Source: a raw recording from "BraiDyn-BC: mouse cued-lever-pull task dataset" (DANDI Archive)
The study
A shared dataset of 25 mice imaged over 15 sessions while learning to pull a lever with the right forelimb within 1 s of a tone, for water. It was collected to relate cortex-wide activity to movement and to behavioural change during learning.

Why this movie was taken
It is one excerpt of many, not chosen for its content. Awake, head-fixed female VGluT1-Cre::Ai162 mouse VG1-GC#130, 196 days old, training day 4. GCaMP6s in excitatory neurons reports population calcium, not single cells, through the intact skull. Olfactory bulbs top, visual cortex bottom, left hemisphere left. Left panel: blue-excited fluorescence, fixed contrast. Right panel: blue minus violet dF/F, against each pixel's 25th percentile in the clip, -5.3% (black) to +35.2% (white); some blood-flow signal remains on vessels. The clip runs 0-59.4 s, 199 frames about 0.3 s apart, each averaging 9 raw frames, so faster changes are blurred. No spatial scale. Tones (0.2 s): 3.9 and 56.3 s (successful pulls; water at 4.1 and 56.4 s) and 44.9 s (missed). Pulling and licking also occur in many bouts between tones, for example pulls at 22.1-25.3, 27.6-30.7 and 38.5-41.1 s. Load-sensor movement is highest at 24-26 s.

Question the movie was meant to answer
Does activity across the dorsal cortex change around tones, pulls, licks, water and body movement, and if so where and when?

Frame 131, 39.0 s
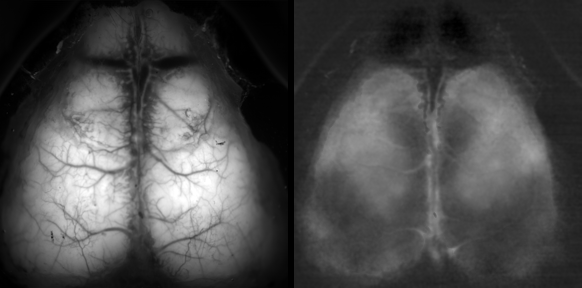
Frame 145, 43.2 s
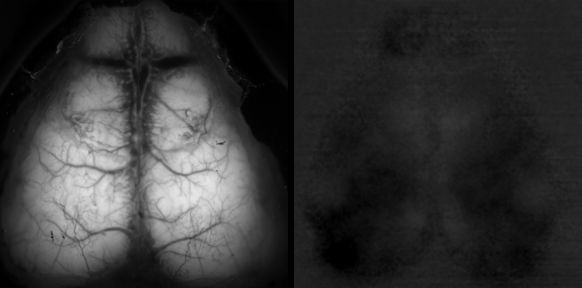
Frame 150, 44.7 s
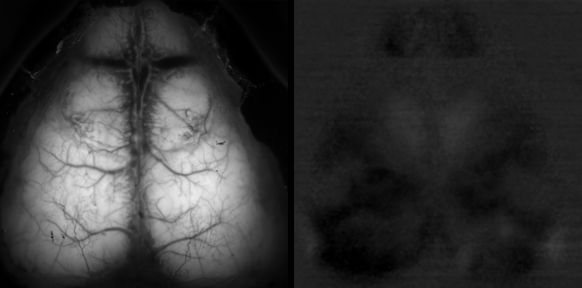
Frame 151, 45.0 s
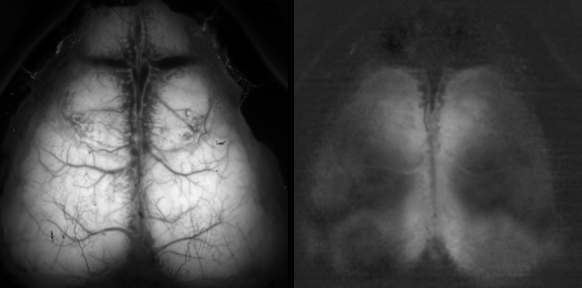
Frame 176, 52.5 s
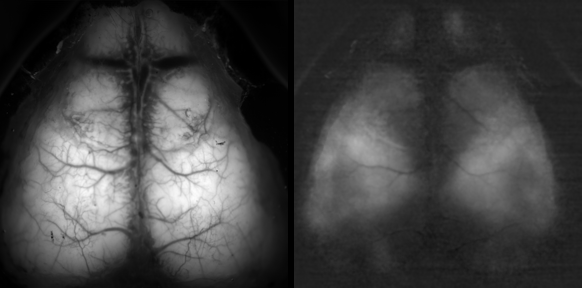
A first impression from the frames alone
The same medial frontal zones are active at onset, then become the low spots of the movement state. Seen: medial frontal cortex is among the brightest tissue at 45.0 s, yet by 45.6 s it is darker than its surroundings and forms the paired low zones; a similar reversal follows 3.9 s and 27.3 s. Limb cortex does the opposite, low in the volley and high afterwards. The notes treat the volley and the paired low zones separately; here they look like two phases of one sequence. Inference: a transient initiation or arousal signal in secondary motor or cingulate cortex may hand over to sensorimotor cortex and then be actively suppressed. Ordinary calcium decay while neighbours rise could explain part of it.

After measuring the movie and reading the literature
Midline frontal cortex flashes first, then lags behind
At the start of some movement bouts (6 of 9 scored in this clip) a strip of cortex beside the midline rises before the limb areas and then looks dark, but only because its neighbours have become brighter: in this clip its fluorescence never fell below its level before the bout.

Tests that the suppression idea needs, such as spike or interneuron recordings, 30 Hz timing and atlas registration, cannot be run here. Those that could be run came out mostly against it.

The first reader saw cortex beside the frontal midline light up as a movement bout began and then become a pair of dark patches, and proposed initiation, hand-over and suppression.

The sequence is real in some bouts. At 45.0 s medial frontal cortex reached 14.8% while limb cortex was at 2.7%; by 46.2 s they were at 9.1% and 21.2%. The blue channel alone shows the same order, so the subtraction did not create it. Medial cortex led limb in 6 of 9 scored bouts here and 14 of 24 in four other behaving movies from three mice in all. The pixels that flash are clearly those that later look dark in 2 of 10 onsets and moderately so in 2; the cited 27.3 s case fails.

Suppression is not supported. Medial frontal cortex stayed above its pre-bout level in 9 of 9 bouts here; it looks dark because its neighbours rose by 12-14% against its 6%. Across movies it sank below that level in 11 of 33 bouts, mainly in two recordings and when it had been raised beforehand. It passed the low end of quiet activity in 0 of 33, and still in none after deconvolution with five decay constants, although the count below pre-bout grew from 11 to 17 with slower constants.

Nor is it one obligatory sequence. Dark patches form without a matching medial onset in 4 of 10 bouts, and are no deeper after a medial lead. Medial peaks favour bout onsets, 26 of 45 against 15 expected, clearly in only two movies. But 16 of 45 lie outside bouts, and a movie with no pulling or licking has 19, so the peak is no specific sign of movement. That movie mostly lacks the sustained limb-dominated state (8% of frames against 30-50%). Sharing with retrosplenial cortex is partly global: it survives removal of the cortical mean well in three of five movies and weakly in two.

I infer two overlapping signals: brief medial peaks, and a lick/pull state strong in lateral frontal and limb cortex but weak at the midline. Their causes are untested. Averaging to 0.3 s blurs timing but cannot swap which area is brighter.

The source paper already says secondary motor cortex quickly returns to baseline after a pull while primary motor and limb somatosensory cortex stay elevated. A lick-aligned study reports earliest signals in secondary motor, cingulate and retrosplenial areas. What remains new is a modest bout-by-bout detail.

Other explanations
Hand-over then active suppression of medial frontal cortex (about 7%).
- For: MF below its own pre-bout level in 11 of 33 bouts, mainly mouse 130 day 5 and mouse 129. After deconvolution the count is 11, 13, 14, 15 and 17 of 33 for tau 0.3, 0.45, 0.7, 1.0 and 1.5 s; main 1-2 of 9. Longer tau makes falling traces more negative mechanically. In the main movie at tau 0.45 s the exception is -0.1%.
- Against: 0 of 33 below the quiet 10th percentile at every tau; one box shift of seven gave 1 of 33. The drop tracks a raised pre-bout level (rho -0.85), which regression to the mean also gives.

Tone or arousal response (about 20% as the main cause of the 3.9 and 45.0 s volleys).
- For: both tones given in quiet in this clip have one.
- Against: 17.7, 21.3 and 27.6 s have no tone, and none of the 11 tones in the other behaving movies coincides with a listed MF-led peak: 2 of 14 in all (peak list a check, tone times from the record). The no-behaviour movie shows no mean MF rise at tones. Tone and first lick at 45 s fall in one frame.

Calcium decay alone (about 10%). Explains MF falling, not AL and limb rising.

Blood flow or motion residue (about 5%). The sinus and veins brighten from 45.3 s; boxes avoid the sinus and blue-only gives the same order, but violet is not available separately.

Display, averaging or excerpting (about 3%). Fixed linear scale, little clipping, no repeated frames. The 0.3 s averaging blurs latencies but cannot swap which area is brighter. The per-clip 25th-percentile baseline shifts absolute zero, not a within-bout change. The excerpt limits the counts.

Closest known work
PMC12307678 (opened in part; nearest): same database and task. MOs recovers quickly and MOp/SSp limb stays elevated. Differs: trial-averaged, one session, medial and lateral MOs not separated in the text read.

PMC8186564 (opened in part): lick-aligned wide-field signal is global but earliest in MOs, anterior visual, retrosplenial and anterior cingulate areas, 320-360 ms before the lick. Same: midline lead. Differs: visual task; no later relative low in the passages read.

PMC10120783 (opened in part): locomotion onset gives widespread activation that falls by steady walk, when S1 nodes are largest. Differs: locomotion; M2 not reported as a low zone in the passages read.

PMC9671502 (opened in part): self-initiated lever pulls, wide-field; limb cortex most informative, a negative phase before the pull. Differs: seconds-scale pre-movement decoding.

PMC8285666 (opened in part): real suppression, but of orofacial sensorimotor cortex after a whisker cue.

Left as new: the bout-by-bout reversal in the same medial pixels (2 clear and 2 moderate of 10), and the low zones forming without a medial lead.

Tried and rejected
- A dip relative to pre-bout as evidence of suppression: follows a raised pre-bout level and never passes the quiet floor with the original boxes.
- Deconvolution with tau 0.3-1.5 s: no bout falls below the quiet floor; below-pre-bout counts grow with tau.
- MF-led peaks as a movement-specific sign: rejected, 16 of 45 lie outside bouts and the no-behaviour movie has 19.
- A private midline event in every movie: weakened, since MF-RSP correlation drops to 0.27-0.28 in 2 of 5 once the global mean is removed.
- Tone as a general cause: 2 of 14 tones (a check list).
- 27.3 s as an example: different pixels.
- Searches for medial M2 suppression during licking or running: nothing matching returned.
- Could not be run: atlas registration, 30 Hz timing, separate violet channel, spikes or interneurons, pupil and face.

